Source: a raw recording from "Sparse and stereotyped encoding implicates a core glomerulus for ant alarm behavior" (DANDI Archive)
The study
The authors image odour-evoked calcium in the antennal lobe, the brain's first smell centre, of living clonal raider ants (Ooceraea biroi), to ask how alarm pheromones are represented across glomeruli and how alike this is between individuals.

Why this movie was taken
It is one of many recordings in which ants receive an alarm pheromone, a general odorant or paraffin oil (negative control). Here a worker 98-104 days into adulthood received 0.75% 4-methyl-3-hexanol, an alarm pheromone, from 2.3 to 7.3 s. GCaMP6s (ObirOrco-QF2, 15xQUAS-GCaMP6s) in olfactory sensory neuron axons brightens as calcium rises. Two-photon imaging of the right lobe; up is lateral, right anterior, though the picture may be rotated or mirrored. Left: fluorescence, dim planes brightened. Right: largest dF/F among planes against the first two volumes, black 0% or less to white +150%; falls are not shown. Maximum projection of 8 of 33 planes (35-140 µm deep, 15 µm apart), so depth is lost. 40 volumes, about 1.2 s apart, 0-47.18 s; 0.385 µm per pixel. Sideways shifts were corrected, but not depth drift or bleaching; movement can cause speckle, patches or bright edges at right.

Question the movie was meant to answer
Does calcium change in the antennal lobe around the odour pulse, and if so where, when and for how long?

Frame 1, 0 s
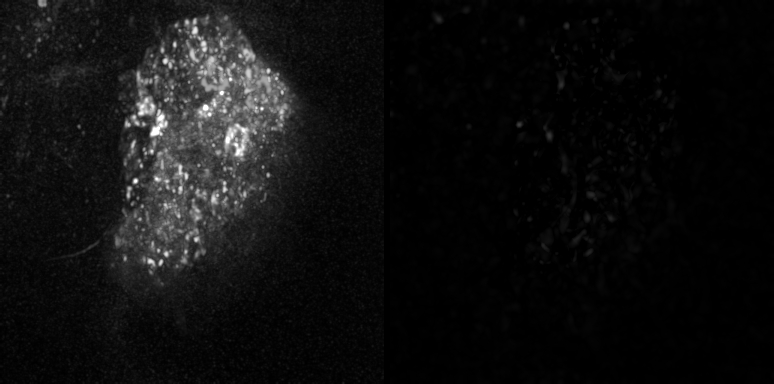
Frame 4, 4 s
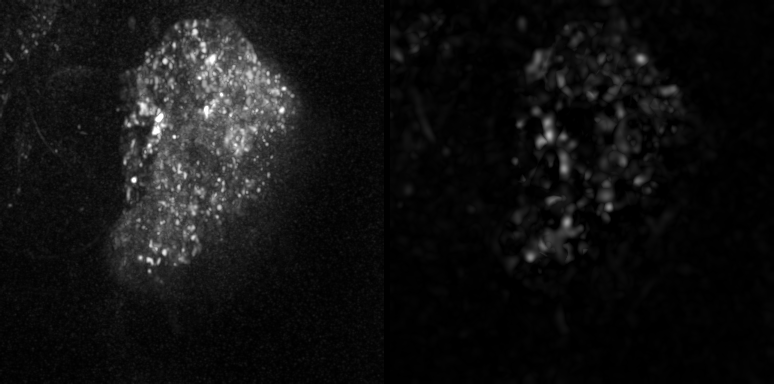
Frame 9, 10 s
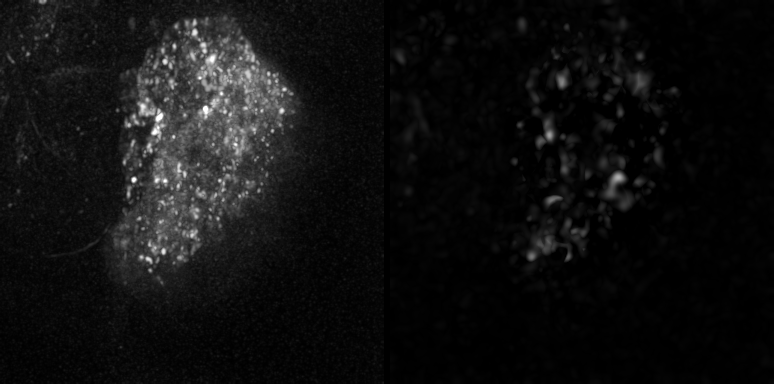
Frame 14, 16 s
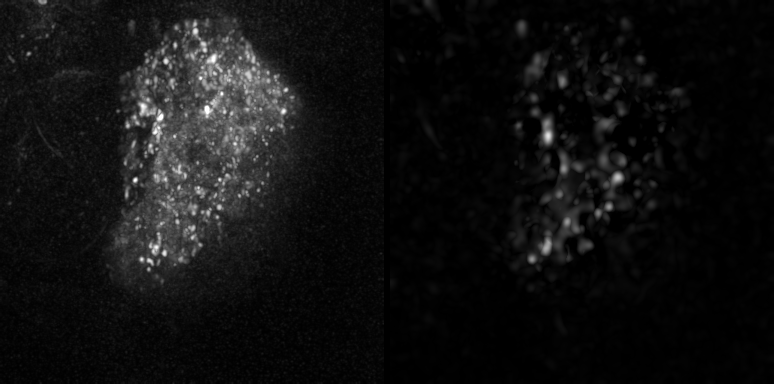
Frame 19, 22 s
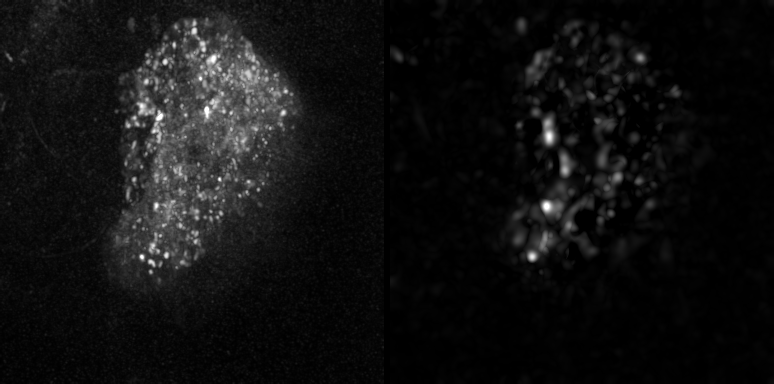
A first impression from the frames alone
One patch of sensory terminals rises late and stays in place, the best candidate for an odour response. Seen: a hook-shaped patch appears at about 7 s, keeps its place, peaks at 12-13 s and loses its body by 15 s. At 12-13 s most other dF/F is low and the posterior-border signal is weak or nearly gone, so the patch is strongest when the lobe looks closest to its baseline position. That is the opposite of the later movement-like patches. Inference: odour-evoked calcium in one or a few receptor-specific axon bundles, delayed about 5 s from the recorded onset. The notes report a matching patch in another trial of this odour in this ant.

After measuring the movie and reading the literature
Alarm scent brightens one smell-centre spot
In one ant, one small spot of smell-nerve endings brightened a few seconds after an alarm scent was switched on, clearly in one trial and more weakly in a second, most likely the ordinary odour response the experiment was built to record.

The deciding control, paraffin oil, was not available, nor was the depth stack. With that limit, the first reader's candidate holds up, and it is ordinary.

Observation. In the main movie the patch is near the level of the rest of the lobe until 6.0 s (11% against 9%), jumps to 36% at 7.3 s and peaks at 73% at 13.3 s, while the rest falls to 5%. Its peak stays within 2 px from frame 8 to 20. A lobe-wide search ranks it first, and raw fluorescence rises to 1.34 times the baseline ratio. One correction: only the lower stem ends by 15 s; the head stays at 41-57% until about 22 s.

Could the display make it? In principle yes: maximum projection of 8 planes and maximum dF/F among planes can turn depth shifts into patches, and this lobe does drift. In the main movie a movement proxy does not predict the rise, and none of 206 control discs does as well. Similar-looking frames do not show it.

Repeat. The second trial of this odour in this ant shows the same hook in the same outline. But its raw fluorescence does not beat the movement proxy: 21 of 202 control discs do as well, and 7 of 202 in dF/F. So the count is 2 of 2 by dF/F, 1 of 2 by raw. Heptanol in the same ant gives no sustained rise (0 of 1), apart from one frame at nominal onset, and survives local registration. Two of three files from other subject ids have a late spot at a similar place, but I could not align those lobes, so I claim nothing beyond this ant.

Cause. Seen: a fixed, late, local rise. Inferred: that it is odour-evoked calcium in a glomerulus. Untested: airflow or solvent.

The delay. The group's later paper reports a 3 s delay before the valves redirect air, treats frames 1-5 as baseline, and averages frames 9-14 as the peak. A rise at frame 7 peaking at frame 12 is what those authors expect. An after-odour response cannot be excluded without odour arrival times.

Known or new. The nearest paper opened, PMC11265976, says the earlier study found two alarm-responsive glomeruli in 90-day-old ants, one named for alcohols. The source paper could not be opened, so I cannot say which glomerulus this is. A fixed spot answering an alarm alcohol is the kind of result already reported. The only leftover hint, hexanol without heptanol, rests on one heptanol trial.

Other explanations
1. Depth or tissue movement: about 9%. For: image correlation falls from 0.98 to 0.83-0.89 in frames 4-12 and about 0.67 later; the repeat's raw signal does not beat the movement proxy; a maximum projection of 8 of 33 planes with a per-pixel maximum dF/F can make patches from depth shifts. Against: main-movie tests (0 of 206 discs as large), quietest surroundings at the peak, same hook in a second trial.
2. Airflow, valve or solvent response: about 4%. The deciding test, paraffin oil, cannot be run here. Against: same ant and delivery with heptanol, patch 3-12% in frames 4-14 after local registration (r 0.86), largest late rise within 14 px only 5.2. Its frame 3 reads 25%, a one-frame jump at nominal onset, and a plane offset could hide a response.
3. Spontaneous calcium event: about 2%. Against: similar timing in two trials (frames 7-8).
4. Timing variant within the odour explanation: a truly slow or after-odour response, about 10%. The rise begins at 7.3 s, the nominal odour end; odour arrival is unknown. Against: published baseline and peak windows assume this lag.

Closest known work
Nearest opened: PMC11265976. Same sensor line and imaging approach; sparse alarm-pheromone responses (medians of 2-4 responding ROIs for 4-methyl-3-heptanone); repeatable glomeruli PGb, PGa and G1-G4; responses expected after frame 5, peak averaged over frames 9-14. Differs: younger ants (2 weeks and 2 months), 3% and 48% doses, hexanol found only in the chemicals table. What is left as new: nothing firm; only a single-trial hint that hexanol and heptanol differ at this spot.
PMC9941220 (opened at hexanol passages): clonal raider ant alarm pheromone and behaviour; no imaging result seen; the passages shown name 4-methyl-3-hexanol only as another ant's pheromone in the references.
PMC2841603 (abstract only): odour-evoked calcium imaging in a Camponotus antennal lobe, other odours.
PMC11449909 (abstract only): odour offset coding in moth receptor neurons, relevant only to the after-odour variant.

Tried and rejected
Across-ant identity: whole-image alignment to the main movie gave correlations of only 0.28-0.38, so matching position is suggestive. The three other subject files may be fewer than three animals: 15993717 and 15993750 look alike by eye. In rec_15996918 the spot ranks third for late rise, behind two stronger spots. rec_15993717: the spot jumps between 0 and 198%, so it is not counted. Positive control: the large late spot in rec_15993750 is recovered by the same movement test (z 3.1 raw, 0 of 210 discs as large). In rec_15996918 the raw test passes (0 of 188) but 2 of 188 discs are larger in dF/F. Assigning the patch to PGa or PGb was rejected for lack of any figure.

